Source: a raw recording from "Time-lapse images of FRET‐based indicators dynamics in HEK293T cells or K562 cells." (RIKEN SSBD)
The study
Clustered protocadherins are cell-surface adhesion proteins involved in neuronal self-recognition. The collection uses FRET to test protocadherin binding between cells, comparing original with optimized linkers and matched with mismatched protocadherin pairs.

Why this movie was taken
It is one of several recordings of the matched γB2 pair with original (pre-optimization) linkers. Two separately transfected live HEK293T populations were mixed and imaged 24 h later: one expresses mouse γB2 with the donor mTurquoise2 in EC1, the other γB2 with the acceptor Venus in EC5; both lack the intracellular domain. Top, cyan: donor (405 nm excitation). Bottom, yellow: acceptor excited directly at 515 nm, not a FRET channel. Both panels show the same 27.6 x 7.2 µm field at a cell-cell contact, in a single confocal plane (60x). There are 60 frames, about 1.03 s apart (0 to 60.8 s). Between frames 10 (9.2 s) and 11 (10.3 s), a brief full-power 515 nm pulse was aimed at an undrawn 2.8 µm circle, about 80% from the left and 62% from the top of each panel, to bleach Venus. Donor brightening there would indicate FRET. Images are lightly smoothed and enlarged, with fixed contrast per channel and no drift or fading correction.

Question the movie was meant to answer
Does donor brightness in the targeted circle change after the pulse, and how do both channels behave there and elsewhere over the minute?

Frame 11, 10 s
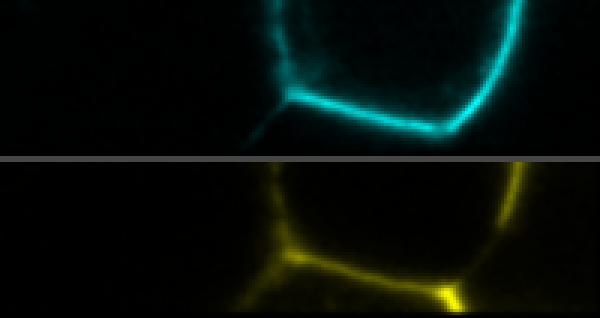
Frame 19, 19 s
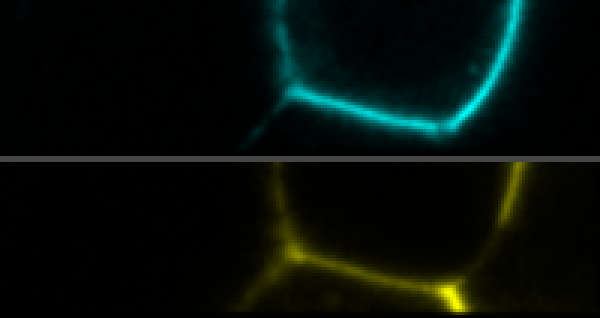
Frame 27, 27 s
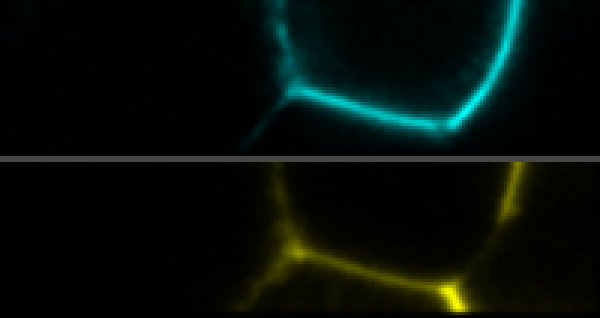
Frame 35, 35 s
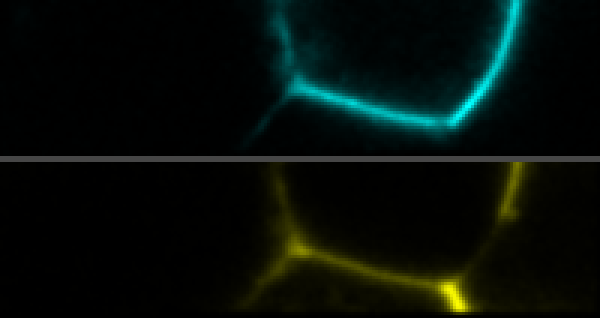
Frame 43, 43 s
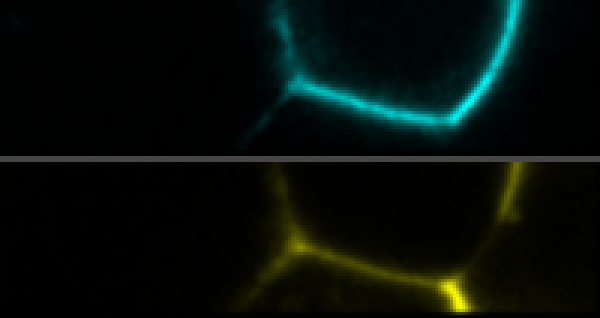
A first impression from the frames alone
Venus-γB2 barely refills a 3 µm gap in 50 s although it lacks its intracellular domain. Seen: both ends of the gap stay sharp and only a faint trace lies between them, with a bright reservoir at the vertex immediately beside it. Established: freely diffusing membrane proteins usually blur such an edge within seconds to tens of seconds. Cytoplasmic anchoring through the missing domain cannot be the cause. Inference: extracellular trans and cis binding probably traps the protein in an array. Crowding in the narrow cleft is an alternative.

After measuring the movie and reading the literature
Tailless protocadherin stays put at cell contacts
In six of seven movies, a bleached 3 to 4 µm patch of a fluorescent adhesion protein at a cell contact regained at most about 3% of its signal in roughly 50 seconds, although the part that normally reaches inside the cell had been removed; what holds it still was not tested.

The tests that would show why this protein stays still could not be run: no movie bleaches free membrane, a binding mutant, a mismatched pair or full-length γB2. What follows establishes the immobility and leaves its cause open.

γB2 here lacks the domain that would connect it to the cell interior, so one might expect it to slide along the membrane. Does a bleached gap in Venus-γB2 fill from its bright neighbours? In the main movie it does not. With the gap followed as the contact moves, and fading corrected, its centre regains 2.3% of the lost signal in about 50 s and its width stays near 3.5 µm. The edges blur very little: diffusion fits 0.0003 µm²/s above and 0.002 below, and the same fit returns known values from synthetic movies, where 0.05 would have visibly refilled the gap. The gap shifts by half a micrometre only because the whole contact does.

Six of seven movies, with both linker sets, recover 3.3% or less; 12 of 13 edges fit 0.002 µm²/s or less. The exception, other4, regains 11.7% and fits 0.01. A pool that exchanged within the first second, or recovery over many minutes, would be missed.

The donor brightens in the gap just after the pulse (6 of 6 measured), so some of this γB2 is close to its partner across the cleft. A relative, γB4, with the same deletion forms an ordered array at HEK contacts, whereas full-length γB4 does not (PMC11830823). Trapping by extracellular trans and cis binding is therefore the leading explanation, at about 55%, but inferred. Against it, haze beside the contact also refills little in the main movie and other2, and more only in other8. If that haze is unbound γB2, the construct is simply immobile; if it is tilted contact seen through a wide pinhole, it says nothing.

The source paper (PMC8593154) bleached to measure FRET. Its Fig. 2d caption says Venus was plotted over time, but I found no statement on mobility. The nearest measurement is Celsr1, with a 13.6% mobile fraction at borders that rises when cis binding or the ectodomain is lost (PMC7857726). Tailless E-cadherin, by contrast, becomes mobile (PMC4728362). Immobile adhesion proteins are familiar; what is left is a number for a tailless clustered protocadherin. The deciding test is bleaching free membrane of the same cells, with cis- and trans-dead γB2, the full-length protein and an inert membrane protein.

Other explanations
1) General immobility of this overexpressed construct: aggregation, cis oligomers on one cell, or binding to other membrane proteins: about 18%. For: off-contact haze refills little in main and other2. Against: in other8 the haze partly fills (0.15 to 0.27; 0.27 to 0.42) while the contact line goes only 0.13 to 0.15; one movie only.
2) Crowding or steric trapping in a packed cleft, without an array: about 17%. Not excluded. Against: 100-fold slowing below typical membrane diffusion seems much for crowding (inference).
3) Crosslinking or damage by the full-power pulse: about 5%. No control. Against: unbleached protein just outside the edges does not blur inward, though damage could extend there.
4) Artefact: about 5%. See fade, drift and synthetic checks; repeats in 6 of 7.
5) No supply beside the gap: rejected, bright contact flanks both ends in main.
6) Anchoring through γB2's own intracellular domain: excluded by the construct; a short remaining stretch or indirect partners are not.

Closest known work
PMC7857726 (Celsr1, eLife 2021), opened, nearest for the measurement: Celsr1 at borders has a mobile fraction of 13.6% over 5 min, cis-impaired Crsh 50.7%, ectodomain-less 74.7%; free edge 39% (p=0.098 against border, n=4). Same phenomenon with controls; different cadherin, tail present.
PMC11830823 (γB4, Nat Commun 2025), opened by keyword, nearest for the protein: ΔICD forms an ordered zigzag in HEK293 contacts. Static EM, other isoform, no FRAP passage found.
PMC8593154, opened: same constructs and bleaching; FRET only.
PMC4728362 (E-cadherin, Biol Open 2015), opened: deleting the tail lowers the immobile fraction to the non-functional level (about 31-35%) and speeds recovery; the opposite of tailless γB2 here.
No FRAP match in PMC3847041, PMC4660814, PMC10544333, PMC8901172. Fernàndez-Monreal 2009, cited by the source, not opened.
LEFT AS NEW: a number for the mobility of a tailless clustered protocadherin at live matched contacts.

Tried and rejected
Could data handling produce it? Frames are single planes, not projections or time averages. The 0.8 px smoothing and optics set the initial edge width but cannot prevent blurring or filling. The one-minute excerpt cannot exclude recovery over many minutes. The narrow field cuts off some reference membrane. 8-bit display hides signals of a unit or so. Saturation affects reference regions in some movies.
Rejected: fade hiding recovery (corrected, 2.3% in main); gap drift as filling (width constant); fixed-window mean in main, 13.9 to 18.6, which includes moving edges. My first submission gave minima gains of 3-6 units; the correct range from a check is about 2-6 units, with other4 at 15, and it is replaced by a check. The lower edge of main, skipped before, is now fitted.
Not used: donor patch staying in register, because any donor entering would also be unquenched. Donor in the gap later drifts up in main (170 to 180) and down in other3 (150 to 134), unexplained.
Not run: every binding, free-membrane and diffusion control (no such bleach in the movies).

